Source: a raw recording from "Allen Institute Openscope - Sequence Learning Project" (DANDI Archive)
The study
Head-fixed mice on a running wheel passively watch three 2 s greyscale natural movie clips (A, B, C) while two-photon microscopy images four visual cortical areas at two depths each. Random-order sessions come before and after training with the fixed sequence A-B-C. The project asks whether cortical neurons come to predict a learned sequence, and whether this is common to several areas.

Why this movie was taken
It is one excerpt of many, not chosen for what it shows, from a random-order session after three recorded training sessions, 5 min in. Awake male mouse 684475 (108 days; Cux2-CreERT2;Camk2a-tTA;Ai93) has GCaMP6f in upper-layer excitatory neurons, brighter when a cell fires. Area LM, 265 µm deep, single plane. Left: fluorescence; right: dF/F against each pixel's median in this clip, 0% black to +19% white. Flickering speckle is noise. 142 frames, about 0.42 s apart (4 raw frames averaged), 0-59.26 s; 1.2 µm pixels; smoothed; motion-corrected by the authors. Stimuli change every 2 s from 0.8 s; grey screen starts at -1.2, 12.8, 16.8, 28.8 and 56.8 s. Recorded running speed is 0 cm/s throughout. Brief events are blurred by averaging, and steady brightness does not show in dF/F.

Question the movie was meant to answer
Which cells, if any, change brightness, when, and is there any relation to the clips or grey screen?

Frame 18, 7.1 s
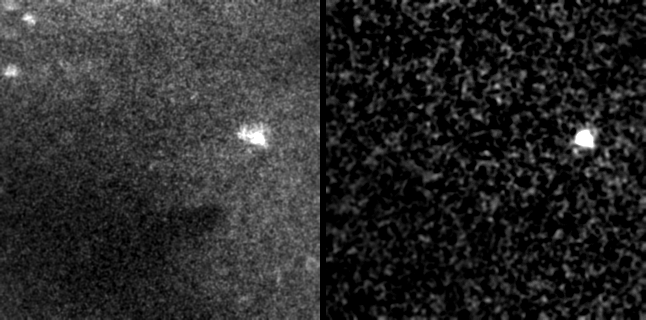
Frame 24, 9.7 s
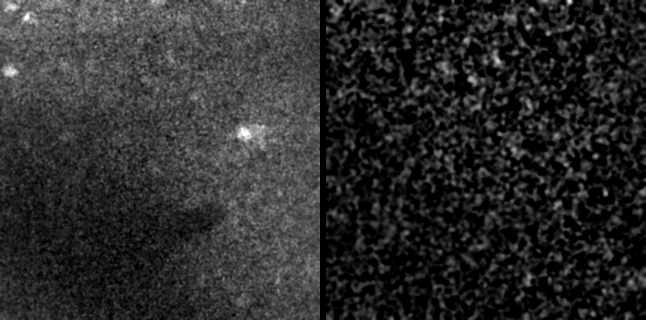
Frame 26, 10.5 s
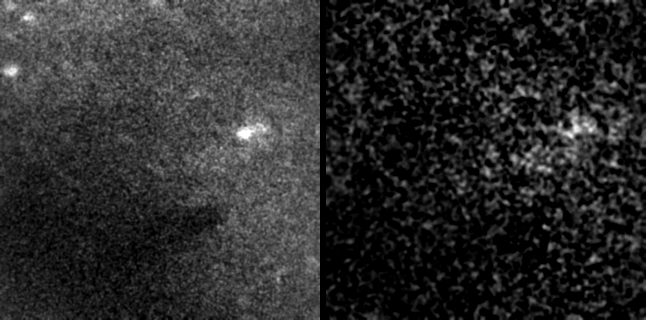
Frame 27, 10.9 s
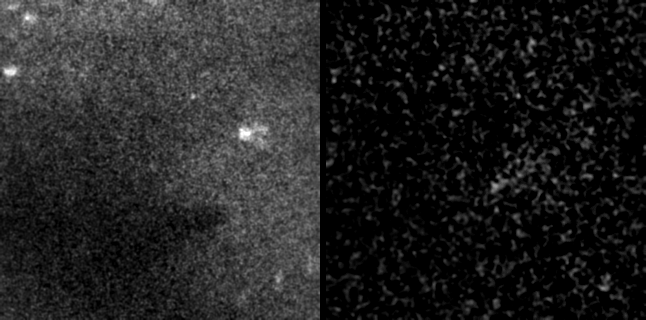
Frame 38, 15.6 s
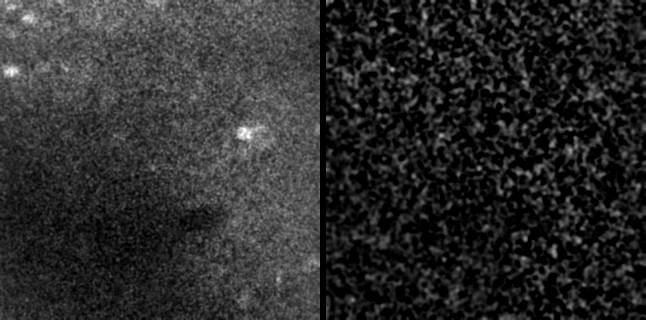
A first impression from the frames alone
The late clip B response may depend on the stimulus before clip B. Sorting the eleven clip Bs in the notes by predecessor suggests a pattern. After grey (14.8, 30.8 s) the neuron bursts both times. After another B (10.8, 22.8 s) it rises faintly once and strongly once. After A (2.8, 26.8, 36.8, 52.8 s) it is faint, absent, absent and strong. After C (8.8, 20.8, 44.8 s) it is absent, absent and weak. Preceding clip content, especially C, may leave the cell or its inputs adapted or suppressed, while grey lets them recover. The trained A to B step gives only one strong response in four, so this clip does not suggest that the learned predecessor helps. The groups are very small and arousal or gaze could explain the variation; this is a hypothesis.

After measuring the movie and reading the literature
Preceding clip does not clearly set neuron's response
One mouse visual-cortex neuron, matched by its neighbours in three recordings, tends to fire near the end of the same movie clip (10 of 23 showings), but how strongly it fires cannot be tied to what was shown just before.

What needs saying first: the test this idea needs, all clip B trials of the full sessions with pupil and gaze, cannot be run on one-minute excerpts. The tests that can be run do not support it, but they are weak.

The neuron is real and separate from its steady neighbour; in the main movie image shifts stay below 0.15 px and neither neighbour nor field mean follows it. It tends to fire 1.5-2 s into clip B. Late events pass 3 MAD in 5 of 11 B trials and 1 of 18 others, the exception being a 33% event late in clip C. Surrounding cells place the same soma in two more recordings of this mouse (landmark correlation 0.60 and 0.77, at most 0.37 elsewhere). There the counts are 3 of 7 against 1 of 22, a day later, and 2 of 5 against 1 of 24, a week before and without training. In all, 10 of 23 B trials against 3 of 64 others. The pre-training repeat is the weakest: one of 400 random regions scored higher. The preference thus seems to precede training. This concerns one cell.

The preceding stimulus is another matter. The reader's sorting matches the pixels roughly: after grey 28.5 and 7.8%; after B 3.8 and 21.9%; after A 5.3, 2.2, -1.5 and 13.4%; after C -0.9, 1.1 and 5.9%. Groups overlap and shuffled labels do as well often enough (p = 0.19; ranks 0.28; grey alone 0.055, uncorrected). Pooling 23 trials gives p = 0.26. A C-preceded B ties for largest next day, and the second largest main-movie response follows B, contrary to simple adaptation.

Measurements against my reading: event counts keep the reader's order, 2/3 after grey, 3/5 after B, 3/7 after A and 2/8 after C; a small shift of the pre-training region makes grey 3/3. A five-fold grey gain would be detected only 37% of the time.

Could processing cause this? Four-frame averaging (0.42 s) blurs bursts and may alter peak sizes; saturation may slightly lower the largest peaks. Neither would create a clip preference in three recordings (inference). Excerpting could well create the predecessor pattern, since it leaves 2-4 trials per group.

I judge the sorting most likely chance grouping of a variable response (70%, inference); gaze, arousal and adaptation are untested causes. The nearest opened paper, PMC8397750, already describes precisely timed, gain-variable movie episodes in V1. Only an LM example is left.

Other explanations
1. Adaptation by the preceding clip, recovery on grey (about 15%). For: grey trials rank 1st and 4th, C trials 5th, 9th and 10th in the main movie; event counts keep the order grey, B, A, C over three movies. Against: the second largest B response follows another B; a C-preceded trial is joint largest next day; not significant pooled.

2. Arousal, pupil or gaze happening to coincide with the predecessor (about 12%). For: plausible and unmeasured here. Against: running is zero; neuropil (rho -0.35, p = 0.30) and 11 other ROIs (rho 0.0) do not track the amplitude. These factors may also cause the variation in the main explanation; this movie cannot separate them.

3. Learned A-to-B prediction (about 2%). Against: A-preceded trials are not raised (pooled one-sided p 0.65-0.74), 3 of 7 show an event, and the late-B preference is already present before training. Only two A-preceded trials are pre-training, so a training change in the A-to-B step itself is untested.

4. Motion, focus or display artefact (below 1%). Against: a check controls in the main movie; these controls were not repeated in the other two.

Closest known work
Nearest: PMC8397750 (opened, passages). Mouse V1 L2/3 cells respond to repeated movie clips in episodes that are precise in time and variable in gain across weeks. Same: an episode at a fixed moment, with changing amplitude. Differs: V1, no predecessor split in the passages read. What is left as new is only an LM example, one cell in three recordings.

PMC9981605 (opened, passages): mouse V1, GCaMP6f, gratings; a model needs both adaptation to the preceding stimulus and expectation. Same: stimulus history. Differs: gratings, V1, populations.

PMC10849505 (opened, passages): V1 L2/3 sequence learning with 250 ms gratings; a decoder separates the same element in different sequences, and the authors consider slow drift. Differs: no movies, not LM.

PMC2860500 (opened, passages): areas 17/18 encode current and previous image after a transition. Differs: early transient, not 1.5 s into a clip.

PMC8397766 (not opened; abstract opening): drift of V1 movie responses over sessions.

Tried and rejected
- Full-session split by predecessor with pupil and gaze: the needed test, not possible here.
- Two windows, raw and rank statistics: no significant predecessor effect. Pooled stratified shuffle, two windows: p = 0.26 and 0.28.
- Gap since last B, time, previous B amplitude: rho -0.27, 0.16, -0.48; all p > 0.15.
- Power: grey gain of 2, 3 or 5-fold detected 14, 23, 37% of the time.
- ROI position in the other movies was centred on the local activity peak (not on stimulus). At positions predicted from landmarks, B preference holds: next day p below 0.001, pre-training p = 0.002.
- Random ROIs, 400 per movie: 99th percentiles 0.75, 0.90 and 2.24% against 7.05, 3.90 and 2.70% for the cell. In the pre-training movie one random ROI reached 3.13, above the cell's 2.70, so that repeat is the weakest. An earlier main-movie draw of 300 had a maximum of 6.96, probably on the cell itself, not checked.
- Events outside late B: late C at 56.7 s (33%) in the main movie; a C trial next day (21.4 s, 8.9% early in C, and 8-10% in the window of the C before it by the scoring used); a late-grey or early-A event pre-training (6.3%).

